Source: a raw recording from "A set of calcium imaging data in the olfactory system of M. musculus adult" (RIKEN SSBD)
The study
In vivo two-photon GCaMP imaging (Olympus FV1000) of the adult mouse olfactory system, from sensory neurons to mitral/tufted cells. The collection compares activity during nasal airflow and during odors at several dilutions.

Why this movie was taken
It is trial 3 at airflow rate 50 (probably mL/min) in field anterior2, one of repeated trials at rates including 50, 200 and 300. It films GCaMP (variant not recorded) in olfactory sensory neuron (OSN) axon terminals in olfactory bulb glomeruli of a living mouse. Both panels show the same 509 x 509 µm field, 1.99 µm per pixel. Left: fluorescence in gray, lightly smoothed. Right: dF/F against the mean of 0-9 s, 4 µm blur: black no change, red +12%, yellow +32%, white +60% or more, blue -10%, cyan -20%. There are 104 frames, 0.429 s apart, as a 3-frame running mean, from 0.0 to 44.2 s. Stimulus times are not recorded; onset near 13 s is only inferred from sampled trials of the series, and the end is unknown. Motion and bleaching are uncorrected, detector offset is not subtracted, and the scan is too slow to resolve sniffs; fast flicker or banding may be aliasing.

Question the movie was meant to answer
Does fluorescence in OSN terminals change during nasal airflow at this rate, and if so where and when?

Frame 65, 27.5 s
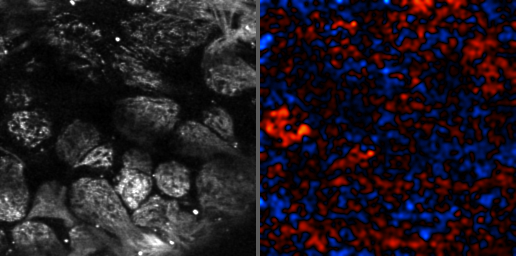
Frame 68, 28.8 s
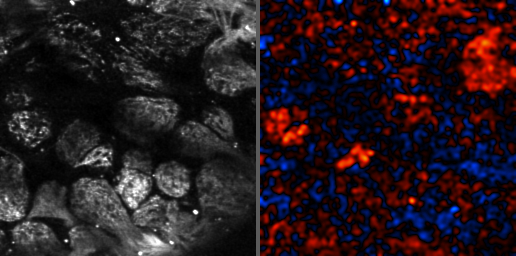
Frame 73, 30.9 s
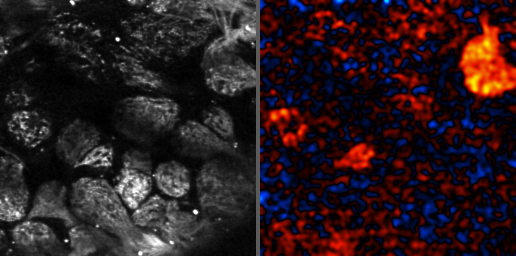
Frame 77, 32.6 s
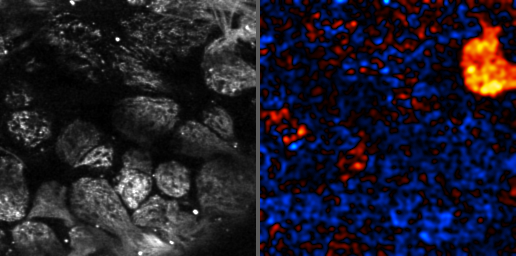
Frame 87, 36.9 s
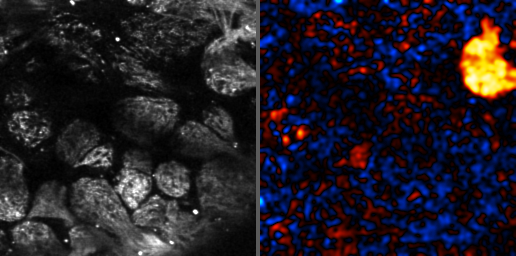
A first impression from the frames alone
A glomerulus with no clear early response loads slowly after the probable end of airflow. Seen: no rise during 13.7-24 s; its outline appears at 27.5 s, fills by 28.8 s, reaches a median near 35% at 36.9-40.3 s, and is still raised at 44.2 s. The notes report the same late rise in the other trials at this rate but not in single trials at 200 and 300. Known: sensory neurons usually respond while the stimulus is present, and a ramp of about 9 s is slow for GCaMP, so continued input is likely. Inference: this is an after-response that stronger flow prevents. Candidates are a trace odor accumulating once dilution by flow stops, changed breathing after the stimulus, release from adaptation or presynaptic inhibition, or a delayed mechanical or secretory change in the mucosa.

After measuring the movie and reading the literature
One smell-input glomerulus lights up after weak airflow
In one imaged area of a living mouse's brain, one cluster of smell-nerve endings stayed quiet during weak airflow, then slowly brightened by about 60% once the air had apparently stopped, in 3 of 3 weak-flow trials checked and 0 of 3 stronger-flow trials.

The cause is untested: the dataset has no valve or breathing trace, sham trial or filtered-air trial. What follows separates what is seen from what is guessed.

Sensory neurons with the same receptor send axons to one glomerulus, which usually brightens while its stimulus is present. One glomerulus at the right edge instead dips by 3-5% during weak flow, then climbs to about 60% above baseline. This happened in 3 of 3 rate-50 trials examined and 0 of 3 stronger trials, two at 200 and one at 300. Onset was 25.7-27.5 s, the climb took about 8 s, and the signal was declining by the end.

The observation survives an anatomical mask drawn without using the rise, registration, ring subtraction and comparison with about 2,000 squares elsewhere, whose largest late changes at rate 50 were 7, 11 and 21%. Drift is at most 0.15 px at rate 50. A 1.3 s running mean cannot make an 8 s rise in one glomerulus. At 200, a 5-6% ring-corrected rise remains, so the effect may be strongly reduced there, not abolished. Three against three trials in one field, with unknown order, cannot separate rate from session block.

Flow offset is inferred. The left glomerulus falls steepest at 23-25 s and the top-edge one at 25-27 s; the rise begins close to the latter. The same timing could be a fixed delay from onset.

A trace odor building up after weak flow is the plainest guess, at about 40%. Three results go against it: the pre-flow baseline is low and equal at 50 and 200; nothing arrives earlier at 200; and another glomerulus stays +35% long after flow at 300, so strong flow does not clear every after-response.

Rebound fits the dip, but the dip is as large at 200 without the rise. Release from presynaptic inhibition fits the timing, but stronger flow should favour it; the neck above the glomerulus brightens while bundles at the field edge do not, so axonal input is undecided. A breathing change has some support: the flow-sensitive left glomerulus is +8 to +12% at 27-32 s, still +10% later in one of three trials. An undocumented second event stays possible.

The reader's interpretation is partly supported: a post-flow rise at the weak rate is seen; that it is an offset response, or that stronger flow prevents it, is inferred. The nearest opened paper, PMC6597857, reports small transients after odor from incomplete clearance. A slow, single-glomerulus, flow-rate-dependent rise was not found in passages read, but the probable source paper could not be read. Shifted flow offsets, sham trials, filtered air and respiration records would decide.

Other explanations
1) Intrinsic after-response of this sensory neuron type (rebound, release from adaptation, mucosal or mechanical change), about 22%. For: dip during flow in 5 of 6 trials raw, 6 of 6 ring-corrected. Against: the dip is no smaller at 200, without a comparable rebound; at 300 it exists only after ring subtraction (raw +5%), so may be made by the correction.
2) Presynaptic disinhibition, about 10%. For: the onset (25.7, 27.5, 25.7 s) is within about 1.5 s of the half-fall of the top-edge glomerulus (26.2, 26.2, 25.7 s), so release when a neighbour stops fits in time; another suppressed glomerulus (bottom) overshoots to +16% in 50_1. Against: stronger flow drives more neighbours yet gives no rise; the neck above the glomerulus rises 17-26%, though it lags and may include terminals or out-of-focus light; bundles at the field edge do not rise (-2 to -3%), which does not support axonal input.
3) Breathing change after flow, about 12%. For: the flow-sensitive left glomerulus shows +8 to +12% at 27-32 s in all three rate-50 trials, and +10% persists in 50_1. Against: +3 and +4% at 36-41 s in the other two, against about +90% during flow.
4) Second event or block-specific protocol difference near 26 s, about 14%. No valve record or trial order. Against: only one glomerulus responds strongly.
5) Motion, focus, bleaching, averaging or display artefact, about 2%. The 3-frame (1.3 s) running mean can blur onset by about one frame, not create an 8 s, 60% rise in one glomerulus; one optical plane was filmed, so no projection is involved.

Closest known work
Nearest opened: PMC6597857 (opened, passages). Same: input-linked imaging in the mouse bulb, including OSN terminals, with activity after a stimulus; it notes small transients right after odor, attributed to incomplete odor clearance. Differs: odor stimulus and artificial inhalation, brief transients; no slow 8 s rise and no flow-rate dependence in the passages read. What is left as new is a slow, single-glomerulus rise after weak airflow, much smaller or absent after stronger flow, in one field.
PMC13116878 (opened, passages): steady basal glomerular activity; cites airflow-induced responses in about 50% of glomeruli and finds a small ambient-odor contribution; no post-flow rise in passages read. PMC3027679 (opened, passages): rat bulb output depends on nasal flow rate; not OSN terminals. PMC12506969 (opened, passages): airflow discrimination and bulb inhibition. PMC7335155, PMC8578712, PMC9352350: opened, passages; odor antagonism, presynaptic control, tuning. PMC4585128: opened, search words not matched. PMC6596515 and PMC4299258: could not be opened. PMC3578271: not opened; abstract reports juxtaglomerular cells coding odor offset.

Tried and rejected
Circular mask: repeated with an anatomical mask and registration; result unchanged. Chance or field-wide change: null squares elsewhere never reach the effect in rate-50 trials. Drift, saturation, repeated frames: too small or absent. Tonic ambient odor washed out by flow: conflicts with equal low baselines at 50 and 200. Suppression depth as the predictor: the bottom glomerulus dips 23-48% at all rates and its late level is only +2 to +16%. My first draft said onset was 2-4 s after offset and that the breathing-sensitive glomerulus stays near baseline; both narrowed, since the top-edge glomerulus falls at 25.7-26.2 s and the left one stays +10% in 50_1. Ten searches found no match.

